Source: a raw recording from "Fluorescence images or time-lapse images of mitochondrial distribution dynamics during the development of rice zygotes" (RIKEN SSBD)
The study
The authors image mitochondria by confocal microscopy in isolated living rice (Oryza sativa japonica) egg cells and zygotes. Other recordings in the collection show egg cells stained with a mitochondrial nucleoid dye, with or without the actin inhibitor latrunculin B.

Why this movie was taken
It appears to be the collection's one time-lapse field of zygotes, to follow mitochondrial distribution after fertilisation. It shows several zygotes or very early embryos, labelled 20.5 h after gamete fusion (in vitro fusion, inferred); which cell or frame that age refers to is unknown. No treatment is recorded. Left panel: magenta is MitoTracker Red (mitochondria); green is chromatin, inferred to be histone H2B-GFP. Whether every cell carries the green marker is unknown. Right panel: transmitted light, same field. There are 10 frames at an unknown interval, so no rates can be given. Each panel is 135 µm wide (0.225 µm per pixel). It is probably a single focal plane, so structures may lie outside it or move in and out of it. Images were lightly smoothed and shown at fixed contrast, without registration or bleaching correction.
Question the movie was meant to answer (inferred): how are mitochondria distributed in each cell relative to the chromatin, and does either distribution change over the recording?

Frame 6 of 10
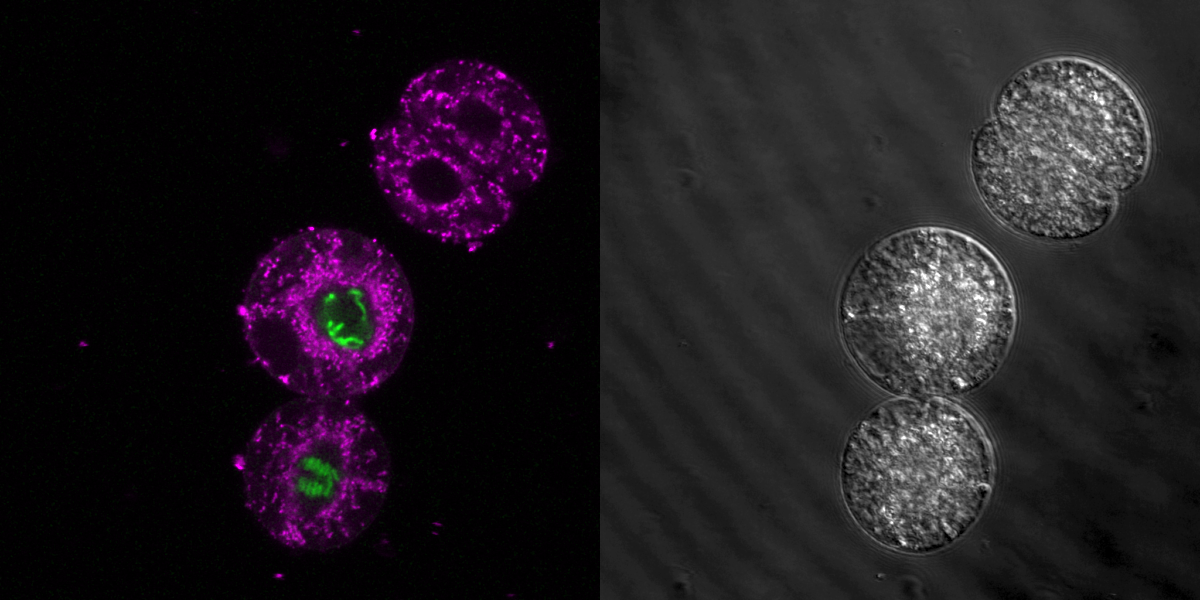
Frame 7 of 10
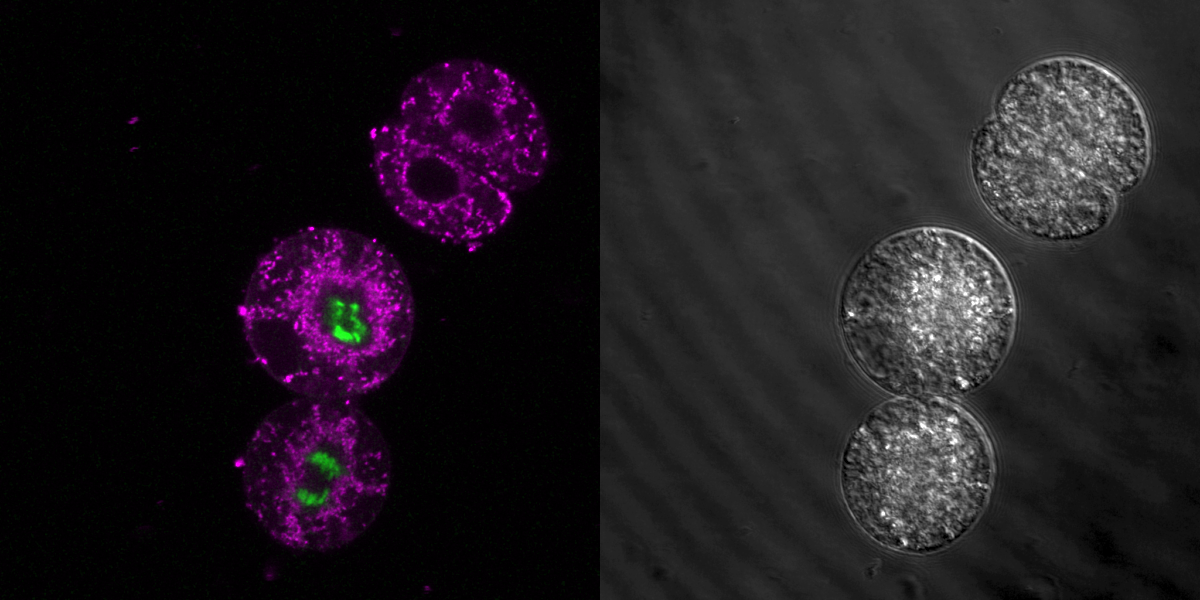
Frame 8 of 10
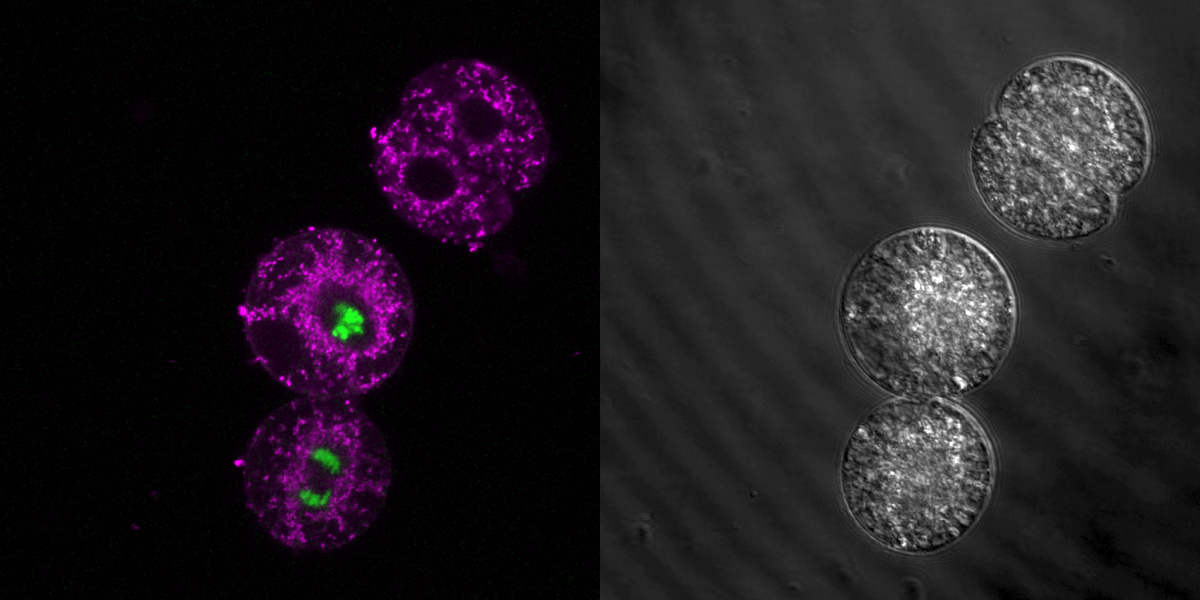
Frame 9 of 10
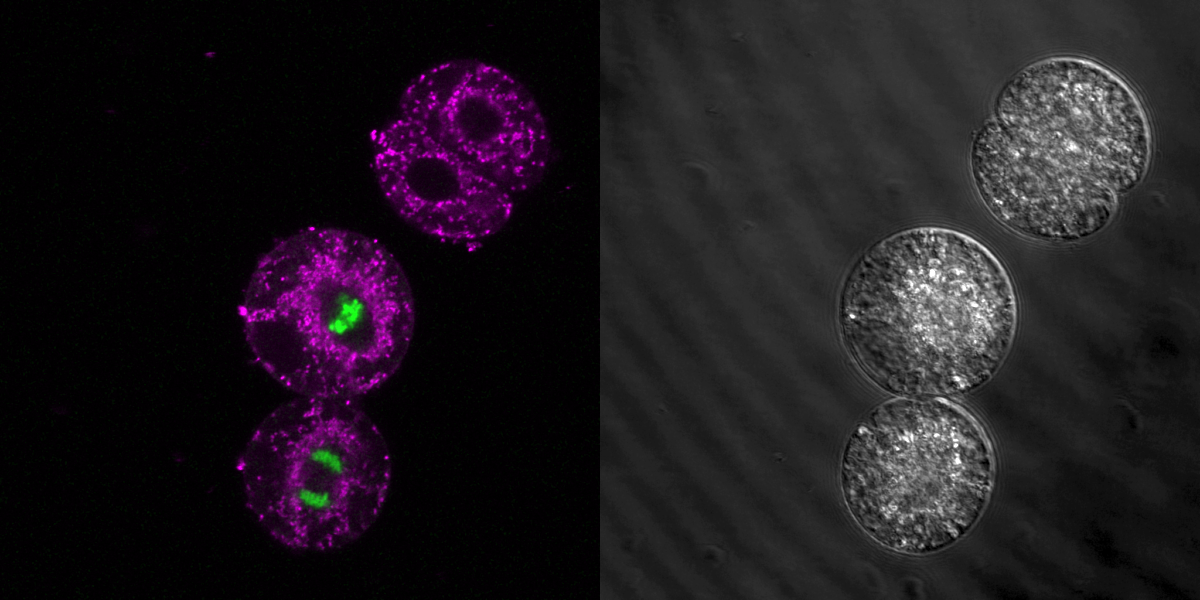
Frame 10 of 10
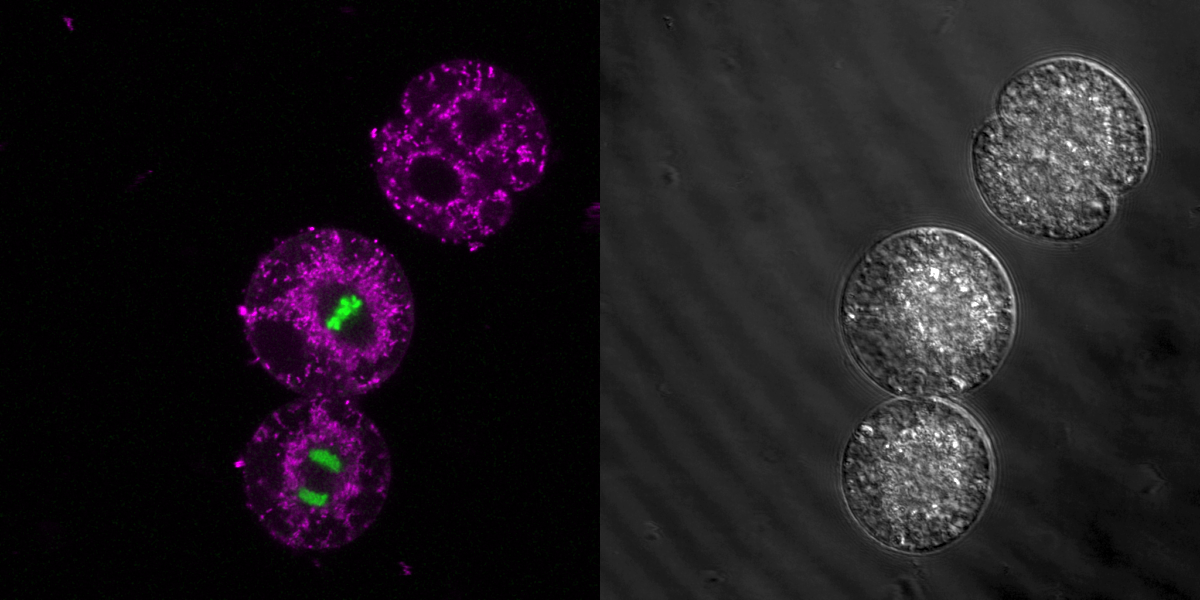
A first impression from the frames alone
Mitochondria gather beside the future division plane after chromatids have nearly stopped separating. Frames: the distribution is steady through metaphase and early anaphase. MitoTracker signal beside the gap then rises and the lateral cytoplasm thins, and both continue through frames 9-10 although the chromatid sets stay about 9.4 µm apart. Mitochondria do not mass behind the sets or enter the gap. Inference: the gathering is timed to late anaphase or telophase rather than driven by chromatid movement, so it may depend on early phragmoplast, ER or actin organisation. It would place mitochondria within reach of both daughters and near the new wall before any wall is visible. The background does not predict this pattern.

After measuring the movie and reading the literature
Mitochondria shift beside a dividing zygote's division plane
In the one rice zygote seen separating its chromosomes, mitochondria moved closer to the future division plane's centre and thinned out near the cell edge, but the move began while chromosomes were still separating and much of it follows the narrowing of the mitochondria-free central zone.

What is missing comes first. One zygote of one goes through anaphase here, in one optical plane. No stack, second dividing cell or cytoskeletal marker exists, so whole-cell redistribution and cause are untested.

The lowest zygote passes from metaphase (frames 1-4) to separated chromatid sets (frames 7-10). Around the metaphase plate lies a mitochondria-free zone, presumably the spindle. In the band containing the future division plane, the ratio of flank to lateral MitoTracker is steady in frames 1-6 (1.7-2.0), then rises to 3.7. Lateral signal falls on both sides; the flank rise is mostly on the left. The late/early ratio peaks near the plane (x1.64-1.68) and is near 1 along the spindle axis. Random directions in the other two bodies reach 1.18 and 1.44, so the excess is real-looking but modest.

The timing claim does not hold as written. Chromatid separation is 4.5, 8.5, 9.4, 9.4, 9.1 µm in frames 6-10. The gap between the mitochondria narrows from about 11 to 7 µm by frame 7 and is narrowest at frame 8 at every setting. Much of the apparent gathering is this geometry: just outside the moving gap edge, density is nearly constant until frame 8 and reaches 0.285 against about 0.245 only at frame 10. The equatorial band's share gains about 3 points, but similar gains occur at most angles and similar changes in the mid cell. A net move to the equator is therefore not shown. The upper pole stays mitochondria-rich throughout, so the final form is a tightened shell.

Processing, bleaching and saturation cannot make this trend. Single-plane sampling could: a tilt of this cell alone would decorrelate both channels, as seen, although outline, transmitted-light sharpness and an adhering particle are stable.

The likeliest account, an inference, is that the broad spindle gives way to a narrower midzone and mitochondria follow its edge, with a small late enrichment that could reflect recruitment to an early phragmoplast.

The record does not report this and the paper was not found. The nearest opened work, on Tinantia meiocytes (PMC6579867), describes organelles moving to the equator from anaphase to telophase as an established type. PMC3749163 cites actin-dependent mitochondrial clustering around the new plant wall. The Arabidopsis zygote study (PMC10095797) reports fragmentation and apical bias in the parts read. What is left is one instance in a rice zygote. Stacks of several zygotes with a microtubule marker would decide it.

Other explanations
1. Active actin- or microtubule-dependent recruitment that starts only after chromatids stop (the reader's inference). For: lateral thinning and a 4-15% rise in gap-edge flank density fall on the plateau. Against: the shift starts earlier, and band gain is not plane-specific. About 0.15 as sole cause.
2. Tilt, roll or z-shift of this cell. For: single plane; both channels decorrelate; chromatin signal rises 257 to 352. Against: drift about 1 px, outline 18.0-18.2 µm, unchanged transmitted-light sharpness, persistent adhering particle, both chromatid sets in plane, neighbours steady. About 0.15; needs a stack, so not excluded.
3. Lateral vacuole growth displacing mitochondria. For: dark lateral areas with cortical mitochondria in frames 9-10. Against: no vacuole marker. About 0.05 alone.
Bleaching, saturation or display: cell mean stable at 0.14-0.16, no saturated flank pixels; rejected.

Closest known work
Nearest: PMC6579867 (opened at passages). In Tinantia meiocytes, organelles evenly spread at metaphase I move to the equatorial zone in anaphase I and form two triangular groups in early telophase I ('neutral-equatorial chondriokinesis'; also larch, Tradescantia, an orchid). Same: timing and flanking geometry. Differs: meiosis, sectioned/EM material, and organelles enter the interzone.
PMC3749163 (opened at passages). HeLa mitochondria are recruited to the furrow after anaphase onset, microtubule-dependent. It cites Sheahan et al. 2004 (not opened): in dividing plant cells mitochondria are uniform, then cluster transiently around the new wall, requiring actin. Differs: HeLa are animal cells; here no wall is seen and mitochondria stay outside the midzone.
PMC10095797 (opened at passages). Live Arabidopsis zygotes: mitochondria fragment at division and are apically biased; no equatorial gathering in the parts read. Same: live plant zygote division.
Left as new: only that a similar shift occurs in one rice zygote, in one plane.

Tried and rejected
Could not be run: z-stack, other dividing zygotes, cytoskeletal markers or drugs.
Ran: bleaching/display (cell mean stable); saturation (none in flanks); drift and global focus; 12 boundary settings; 8 gap settings and gap-edge frame; all-angle nulls in both other bodies.
Correction: the upper-cell region used in checks was misplaced, so its values there are discarded; a check repeats it on a segmented mask (correlation low, 0.34-0.46, but steady).
Rejected: net transfer to the equator, because band share is not plane-specific. The mid cell is only reaching metaphase, so it is a time control, not a repeat. Intensities were approximately de-gamma'd (1/0.8) and are relative. Smoothing and contrast are the same for all frames and could not create the time trend; single-plane sampling could.

